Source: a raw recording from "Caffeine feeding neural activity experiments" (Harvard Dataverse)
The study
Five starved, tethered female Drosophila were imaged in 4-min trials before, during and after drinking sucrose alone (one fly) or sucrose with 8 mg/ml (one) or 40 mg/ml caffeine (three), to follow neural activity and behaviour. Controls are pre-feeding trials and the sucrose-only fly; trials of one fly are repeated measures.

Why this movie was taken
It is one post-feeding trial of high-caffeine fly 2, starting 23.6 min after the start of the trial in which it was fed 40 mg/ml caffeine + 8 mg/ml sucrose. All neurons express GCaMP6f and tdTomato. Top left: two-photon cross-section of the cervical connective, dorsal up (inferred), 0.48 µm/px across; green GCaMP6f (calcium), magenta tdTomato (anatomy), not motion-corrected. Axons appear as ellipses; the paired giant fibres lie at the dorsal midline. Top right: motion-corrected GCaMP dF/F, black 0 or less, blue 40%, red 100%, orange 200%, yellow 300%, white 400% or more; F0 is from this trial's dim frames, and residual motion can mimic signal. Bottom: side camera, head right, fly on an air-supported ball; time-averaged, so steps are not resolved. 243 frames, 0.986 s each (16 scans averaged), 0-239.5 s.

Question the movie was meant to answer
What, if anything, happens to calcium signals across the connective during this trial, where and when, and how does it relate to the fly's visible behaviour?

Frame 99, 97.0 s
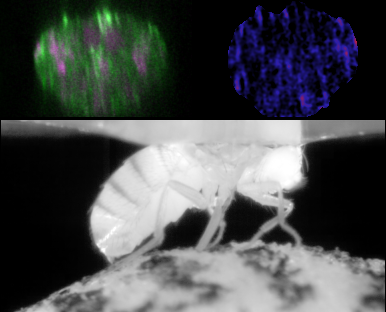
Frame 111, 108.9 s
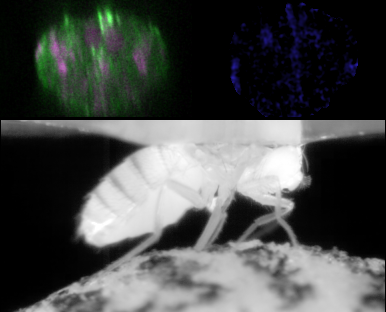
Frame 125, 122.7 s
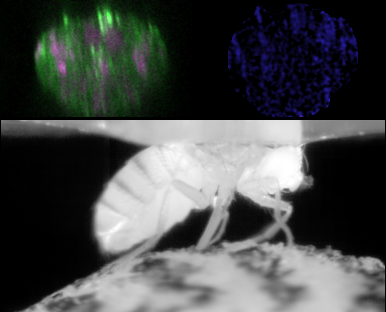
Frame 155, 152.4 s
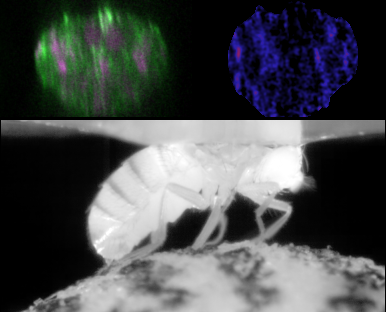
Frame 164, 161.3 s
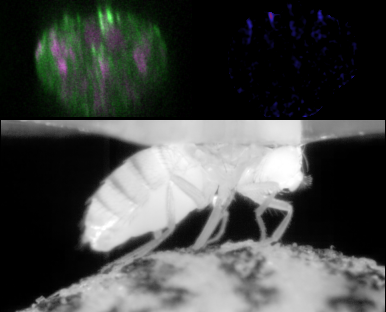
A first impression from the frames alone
Mouthpart withdrawal with a diffuse calcium rise recurs about every 23-30 s from 97 s onward. The noted withdrawals fall at about 97, 126.7, 149.4-150, 178, 207.8 and 237 s, so the gaps are roughly 30, 23, 28, 30 and 29 s. Earlier ones (4, 40.6, 47, 81 s) are irregular. The notes treat these as separate events and never mention a period. A slow rhythm that becomes regular could be a post-ingestive motor rhythm (crop emptying, swallowing, regurgitation-like movement) or a slow central oscillation, possibly caffeine-driven. The intervals come from the note times; the mechanism is inference. Five intervals are few and could be chance.

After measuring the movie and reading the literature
Recurring mouthpart tucks with midline neck calcium rises
In one four-minute recording of one fly, starting about 24 minutes after its high-caffeine feeding trial began, the mouthparts were tucked in ten times, and eight of the ten tucks came with a weak calcium rise at the middle of the neck nerve that stood out from the rest of the recording; the last five gaps were about 28 seconds, but a regular rhythm was not established.

What cannot be shown comes first. The test the claim most needs, this same fly before feeding and in later trials at full camera rate, could not be run. The rhythm test came out mixed: the last five gaps are even (27.8 +/- 2.9 s), which random placement gives with p = 0.003-0.02, but the fly's own intervals reshuffled give it 23% of the time and the whole-trial autocorrelation is not significant. The window was chosen after looking. No clock is claimed.

What is seen: ten times in four minutes the fly draws in its mouthparts for one or two seconds. Its head stays still. The abdomen tends to be drawn in too, but most abdominal inward peaks (19 of 25) occur without a withdrawal.

In 8 of 10 withdrawals, midline calcium signal exceeds the 95th percentile of the rest of the trial, before and after correcting for image shift and tdTomato, and no other frame reaches the median event peak. The wider rise is weaker: the average raw GCaMP gain is 12% against 0.9% for tdTomato, yet inner-area signal and green/red ratio exceed the same limit in 0 of 10, partly because the separate dorsolateral activity sets a high limit. So 'whole cross-section' is narrowed to the midline.

Could processing produce it? The dF/F panel uses dim frames as F0, a colour scale that I decoded approximately, and 16-scan averages, so brief movements blur into one frame. The tissue shifts sideways by up to 2-3 pixels at several events, so the rim spots are suspect. In-plane shift does not reproduce the map and tdTomato is flat, but one plane cannot exclude a focus change, and G/R is not significant after regression.

A different pattern, bilateral and midline-sparing, follows the six withdrawals from frame 83 to 211 as a group. Left-out testing supports only the one after frame 211 alone, with 181 marginal. It is a lead.

Other movies: coupling is present in 2 of 4, including the sucrose fly, among leg blur, and absent in 2 of 4. None shows the late regularity. Caffeine, digestion and mechanism are untested.

The nearest paper opened, Hermans et al., reports larger waves after 29 min. What is left as new is small: a midline signal locked to mouthpart withdrawal in one trial of one fly.

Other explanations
(1) Residual motion or focus change explains the rise: for, sideways shift at events (p < 0.005), rim spots, G/R not significant after regression, 0 of 10 inner-area events; against, tdTomato flat, midline 8 of 10 after regression, simulated in-plane shifts do not match the map (r -0.09 to 0.11). Focus change was not directly testable in one plane. Probability 0.25.
(2) True slow oscillator of about 28 s: for, last five intervals and second-half tip autocorrelation; against, irregular first third, reshuffle p = 0.23, whole-trial p = 0.59, post hoc window. Probability 0.15.
(3) Crop, swallowing or regurgitation rhythm: crop not visible; no droplet in the frames viewed; untested. Probability 0.1.
(4) Haemolymph or ventilatory pumping: periodic abdominal pumping exists in mosquitoes, but in 2.8 s bursts at 1.98 Hz occupying 45% of the time; here only 6 of 25 abdominal peaks match. Probability 0.1.
(5) Prelude to the high-caffeine waves: for, dose, timing, near-immobility, large second phase after frames 181 and 211; against, only 1 of 6 cycles significant alone, midline spared, order differs from the published waves. Probability 0.15.
These are not mutually exclusive with the best explanation.

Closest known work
Nearest: PMC9411199 (Hermans 2022; opened, read in part). Same preparation and high dose, waves in the connective with a rigid pose and micromovements; they are later (more than 29 min), larger, spread over the whole connective with giant fibres last, and are not described as locked to mouthpart withdrawal. Left as new: the withdrawal-locked midline rise (8 of 10 events, one fly).
PMC10076225 (opened at passages): ascending axons in the connective encode discrete acts including proboscis extension, with extension neurons integrating over tens of seconds; extension, sparse lines, no caffeine.
PMC2944847 (opened at passages): periodic abdominal contraction in mosquitoes; no mouthpart or neural recording.
PMC10168698 and PMC6395010 (not opened, abstracts only): global brain activity with walking; brain and locomotion.

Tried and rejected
Head movement as the source of tip dimming (0.05 px or less). Pure in-plane shift as the source of the event map. tdTomato brightness change (p = 0.77). Walking as the source: inner dF/F against ball motion r = -0.13 here, 0.54 in the sucrose fly. A whole-trial clock. A claim that the whole section rises at each event (0 of 10). A claim that each withdrawal is reliably followed by the second phase (1 of 6 alone). Abdominal contraction as a one-to-one partner (6 of 25 peaks). Control tip events as clean replicates. Literature searches for crop rhythm, proboscis at rest, heartbeat reversal, ventilation, seizures and caffeine calcium oscillations gave no match.

